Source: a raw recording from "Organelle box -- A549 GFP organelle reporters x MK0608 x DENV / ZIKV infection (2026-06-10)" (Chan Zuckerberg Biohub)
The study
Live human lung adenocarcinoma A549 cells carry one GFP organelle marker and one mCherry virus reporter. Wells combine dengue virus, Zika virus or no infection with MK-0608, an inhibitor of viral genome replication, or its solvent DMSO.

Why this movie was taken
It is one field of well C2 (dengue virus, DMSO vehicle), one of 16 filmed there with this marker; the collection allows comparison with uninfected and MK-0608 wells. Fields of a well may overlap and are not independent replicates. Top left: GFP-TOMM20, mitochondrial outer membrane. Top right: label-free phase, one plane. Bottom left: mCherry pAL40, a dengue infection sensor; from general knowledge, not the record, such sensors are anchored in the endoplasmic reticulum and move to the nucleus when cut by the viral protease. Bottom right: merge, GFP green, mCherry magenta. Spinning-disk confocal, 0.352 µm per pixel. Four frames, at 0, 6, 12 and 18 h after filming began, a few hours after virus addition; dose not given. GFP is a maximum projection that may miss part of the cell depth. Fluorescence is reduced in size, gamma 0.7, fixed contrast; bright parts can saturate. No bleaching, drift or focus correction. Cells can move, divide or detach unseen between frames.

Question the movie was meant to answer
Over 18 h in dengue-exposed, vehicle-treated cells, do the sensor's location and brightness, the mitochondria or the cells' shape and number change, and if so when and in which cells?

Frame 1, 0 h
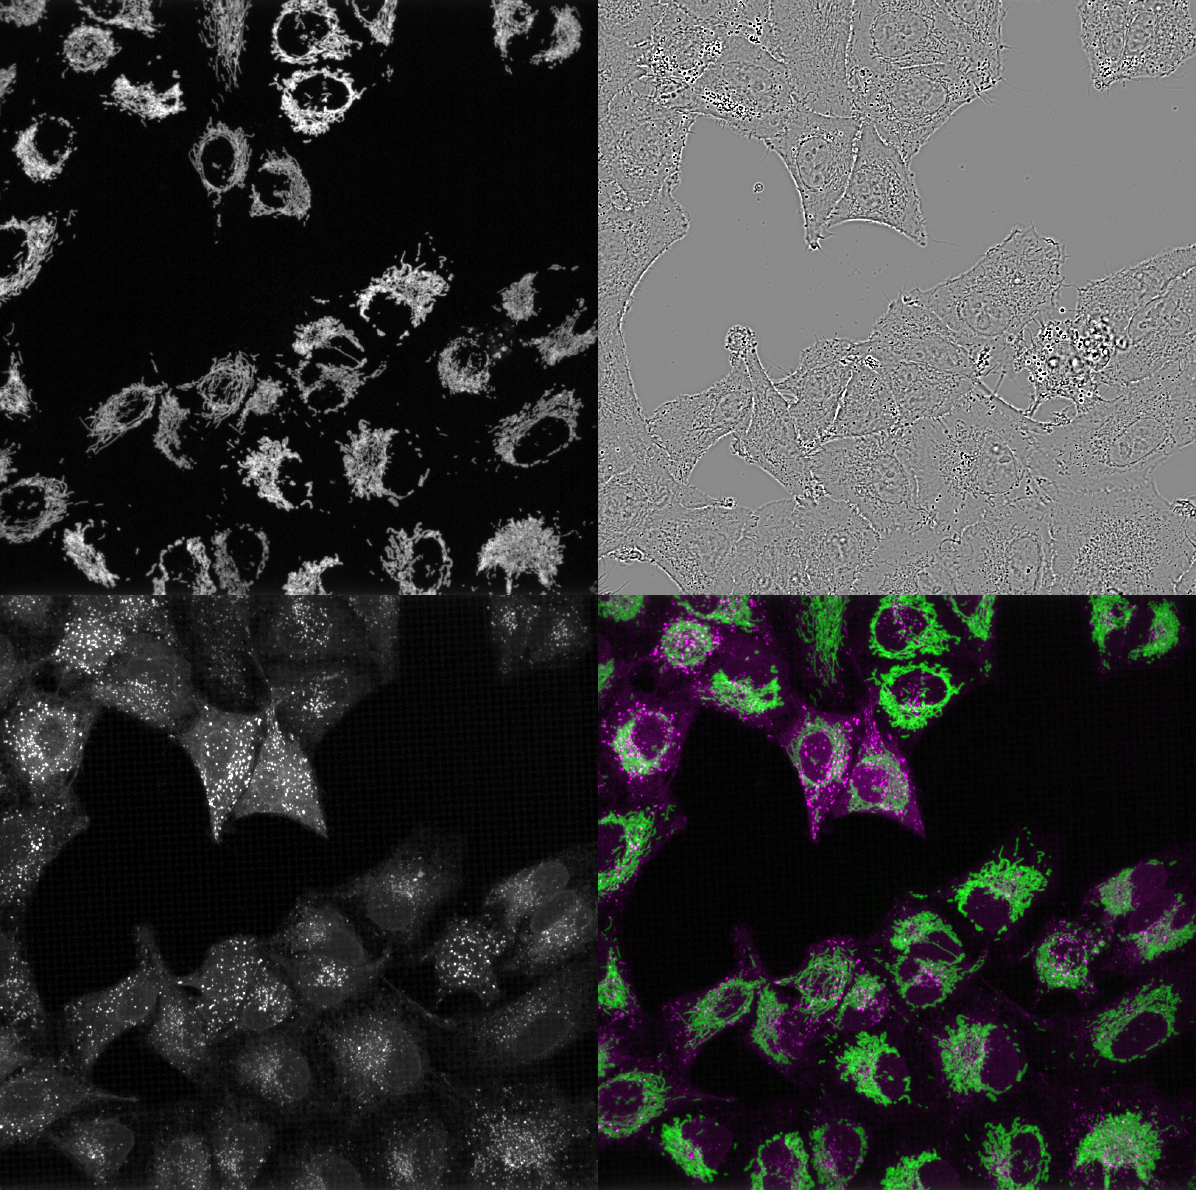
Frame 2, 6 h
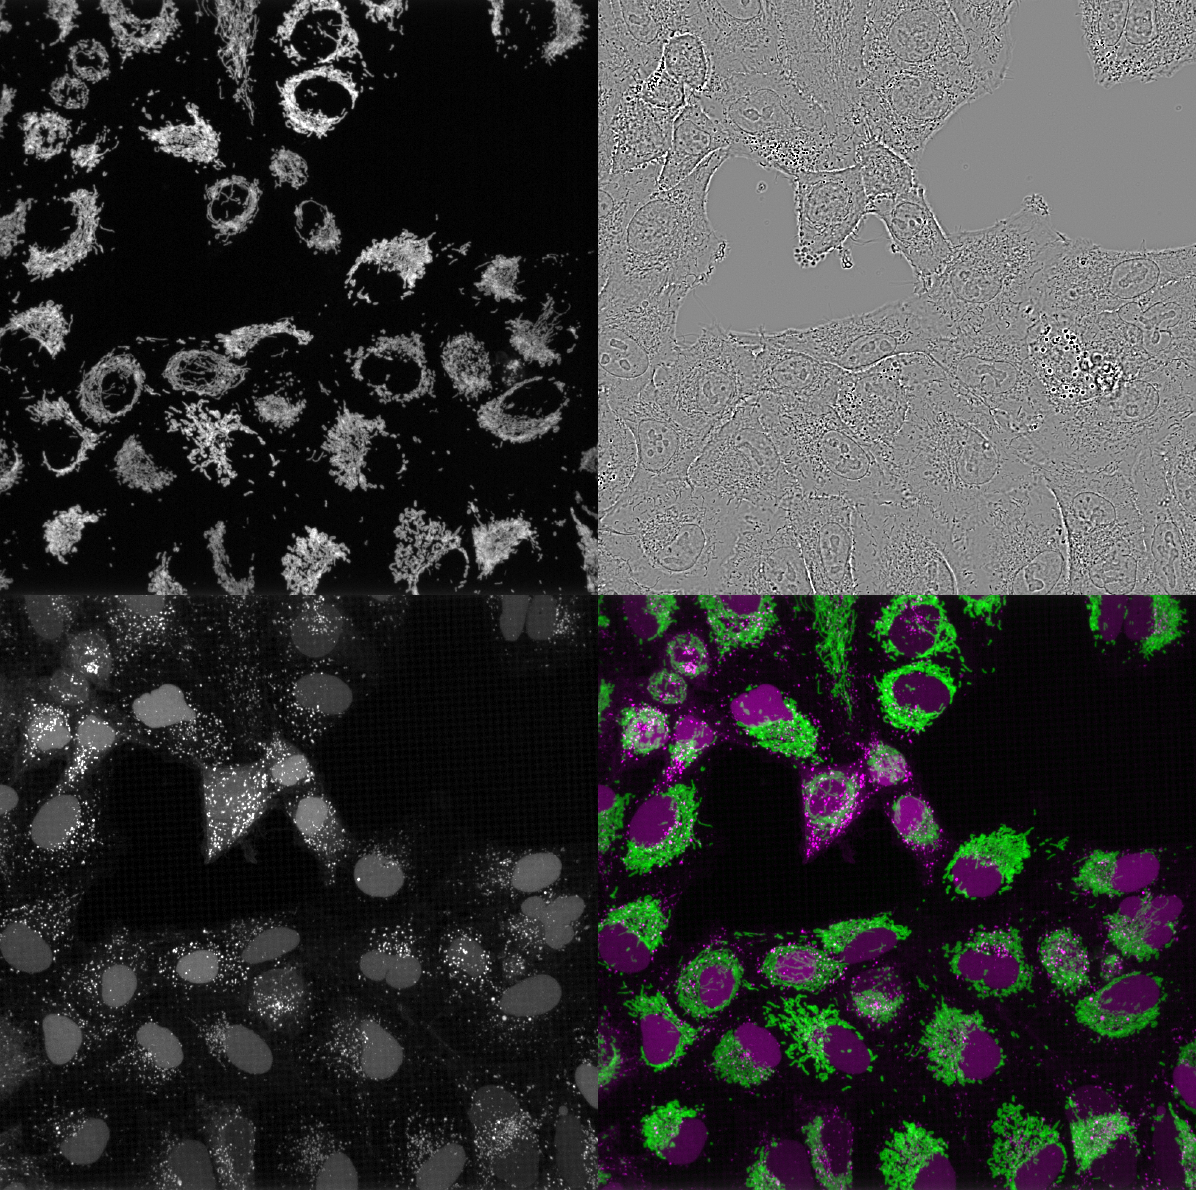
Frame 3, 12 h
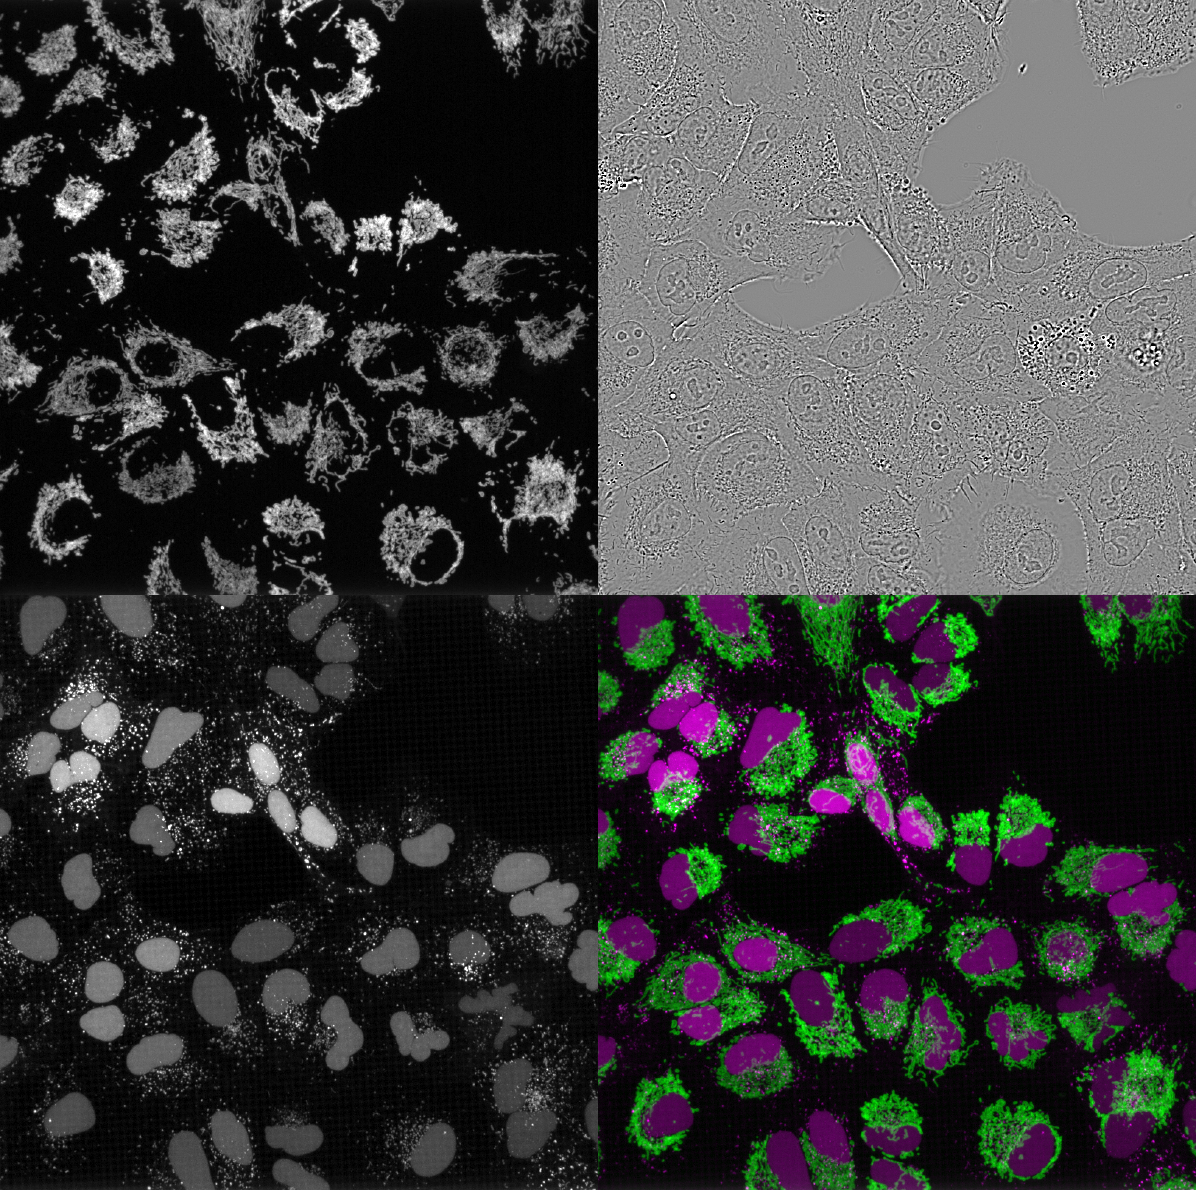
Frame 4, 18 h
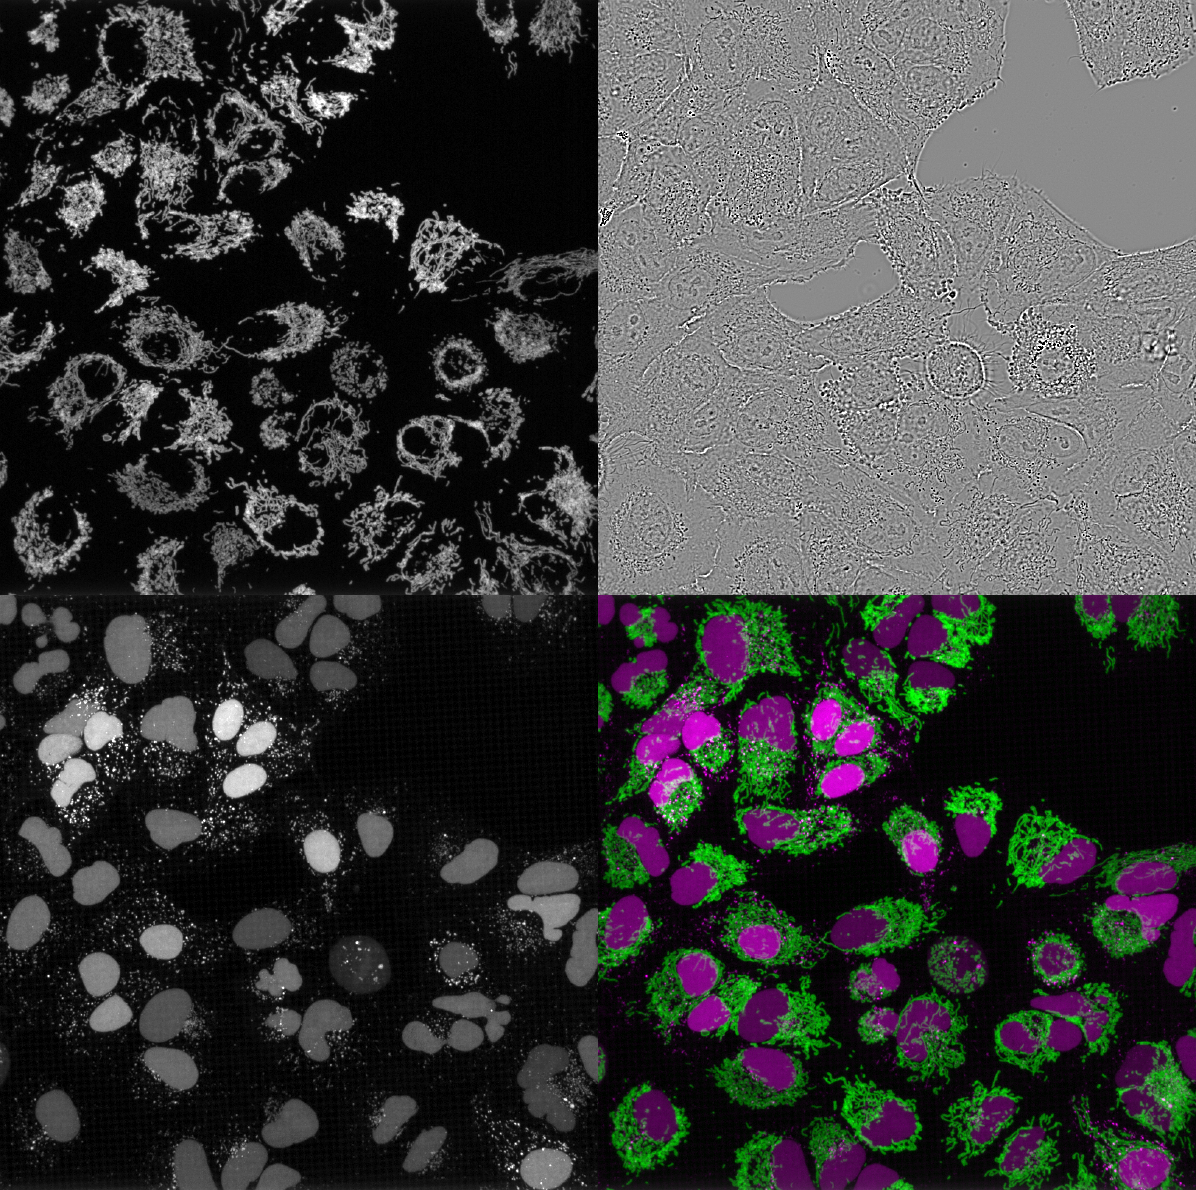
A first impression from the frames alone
Lobed, notched and fragmented nuclei become conspicuous in a population that keeps dividing and does not visibly die. Seen: few mCherry-filled nuclei are lobed at 6 h, but many are indented, multi-lobed or in pieces at 12 and 18 h. In one upper-sheet nucleus the lobing deepened without visible division, and several hollows face mitochondria and puncta. Known: flavivirus replication membranes gather beside the nucleus, and Zika protease has been reported to disturb mitosis through a host cytoskeletal target. Inference: perinuclear membranes may press on the nucleus, division may fail under protease activity, or this A549 line may simply have irregular nuclei that the sensor now reveals. Lobed nuclei in uninfected cells and in unswitched cells weaken a virus-specific reading. The deepening without visible division is the part that a baseline does not easily explain.

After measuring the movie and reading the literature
Lobed nuclei are real; dengue link not shown
Some nuclei in dengue-exposed lung cells are truly lobed or in pieces (7 of 41 measured at 18 h), but 67 of 69 nuclei followed without a seen division kept their shape over 6 h, lobed nuclei also occur in uninfected cells, and the comparison that would tie them to dengue could not be made.

The decisive test could not be run. Uninfected nuclei are not filled by the sensor, so their lobing and the shape of their daughter nuclei could not be counted. No DNA, lamin or viral marker is shown.

What is seen: in dengue-exposed A549 cells some sensor-filled nuclei are lobed, crenated or in pieces at 12 and 18 h. In the main field 1/23, 6/38 and 7/41 had solidity below 0.90 at 6, 12 and 18 h, a rise that chance could give (p=0.24); a sister field was flat at 4/21, 4/31 and 4/37. More nuclei become visible as the sensor enters them. One sister-field nucleus was lumpy before its sensor switched, and uninfected cells show occasional bilobed or multi-compartment nuclei by eye.

Deepening without division is rare: 2 of 69 matched nuclei lost more than 0.05 in solidity over 6 h. The larger loss, 0.96 to 0.65, also dimmed while other matches brightened; I infer a mitosis that may not have split the cell. Outside that set, one nucleus near (555,320) does deepen, 0.88 to 0.85 to 0.73, around a hollow with mitochondria and puncta. My hand exclusions may hide others.

Daughter pairs were less regular than persisting nuclei overall (15 pairs, median of pair means 0.927 against 0.957; within-field permutation, one-sided, p=0.03), but 11 of 15 pairs were not lobed on average, the difference is absent in three of five field-intervals, reversed in medians in D2_12, and p=0.06 without the main movie. Only 8 of 27 low-solidity objects at 18 h were assigned newborns. Assignment was by eye and not blind. A link to division is therefore a lead, not a result.

MK-0608 fields have 8/45 and 8/43 at 18 h, including unsplit nuclei. Their sensor still switches, later, so they are not protease-free controls.

Could the display do it? The GFP is a maximum projection; the record does not say how the mCherry plane was made. Overlap or neighbouring nuclei can mimic two lobes, and six-hour sampling hides divisions. Neither explains single nuclei with several even lobes, some with matching outlines in the phase panel.

Nearest opened paper: PMC8699624, Zika bean-shaped nuclei beside viroplasms that DENV-2 also forms. What is left is a live description without an uninfected comparison. Baseline irregularity plus some lobed re-formation after mitosis is the best account, about 50%; cause and virus dependence are untested. Scoring the archive's virtual nuclear stain blind, by division history, would be the next test.

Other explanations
1. Visibility only, no new lobing (about 20%). For: C2_9 fraction flat; main rise p=0.24. Against: several individual smooth nuclei are followed by lobed ones.
2. Juxtanuclear replication membranes or microtubule organiser press on nuclei (about 15% as main cause). For: hollows face a round cluster of mitochondria and puncta; (555,320) deepens; DENV-2 viroplasms and bean-shaped nuclei beside Zika ones are reported. Against: 67 of 69 persisting matches did not deepen by more than 0.05; no viral or ER marker; test needs dsRNA or NS3 stain, not available.
3. Viral protease disturbs mitosis or envelope re-formation (about 13%). For: lobed daughters in sensor-switched cells. Against: smooth daughters in equally switched cells; no uninfected count. Similar lobing in MK-0608 fields does not exclude it, since the sensor still switches there.
4. Death fragmentation (under 5%). Against: lobes evenly filled, mitochondria still networked.
5. Segmentation, overlap in projection, puncta at edges: explain some low solidities (e.g. merged objects in D2_7 and D2_12), not the crenated shapes visible by eye.

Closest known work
Nearest, PMC8699624 (opened, passages): Zika forms toroidal viroplasms with the adjacent nucleus typically bean-shaped; DENV-2 forms similar viroplasms, more slowly; the few mitoses seen in infected cells appeared normal. Same: concave nucleus facing a juxtanuclear body. Differs: SNB19, stained fixed cells, no division history. Left as new: only the live description of multi-lobed nuclei by division history in dengue-exposed A549, without an uninfected comparison.
PMC7354628 (opened, passages): nuclear envelope and nucleoporin changes in DENV and Zika, Huh-7; cites kidney-shaped nuclei in Zika. No lobing time course in passages read.
PMC13672370 (opened, passages): mitotic slippage gives deformed, low-solidity nuclei in RPE-1; cytokinesis failure does not. No virus in passages read.
PMC9640912 (opened, passages): ER-anchored DENV sensor reaching the nucleus from about 8 h in U2OS; no shape scoring in passages read.
Abstracts only: PMC4350100 (nuclear lobulation from faulty reassembly after YB-1 knockdown), PMC13761373 (blebs typically form within 12 h of mitotic exit), PMC5180086 (Zika and mitosis abnormalities in neural progenitors).

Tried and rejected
My first draft said most newly lobed nuclei follow division; withdrawn, since only 8 of 27 low-solidity objects at 18 h were assigned newborns. The nucleus-level p=0.0002 ignores pairing and field and is replaced by the pair-level tests. Adaptive-threshold segmentation merged neighbours and cell bodies; dropped. Segmentation of uninfected and 0 h frames failed. The split of (555,320) failed at 18 h and was replaced by direct thresholds at three levels (0.75, 0.73, 0.72); its 6 h value may include some cytoplasmic puncta. Five main 18 h objects (mitotic cell, mis-splits, ambiguous lineages) were excluded from the persisting set by hand, some of them lobed, and matches changing area by more than a third were dropped, so the persisting set may understate deepening. Uninfected crops in a check have integer overflow in bright puncta. Searches on dengue with mitosis or multinucleation found nothing direct.

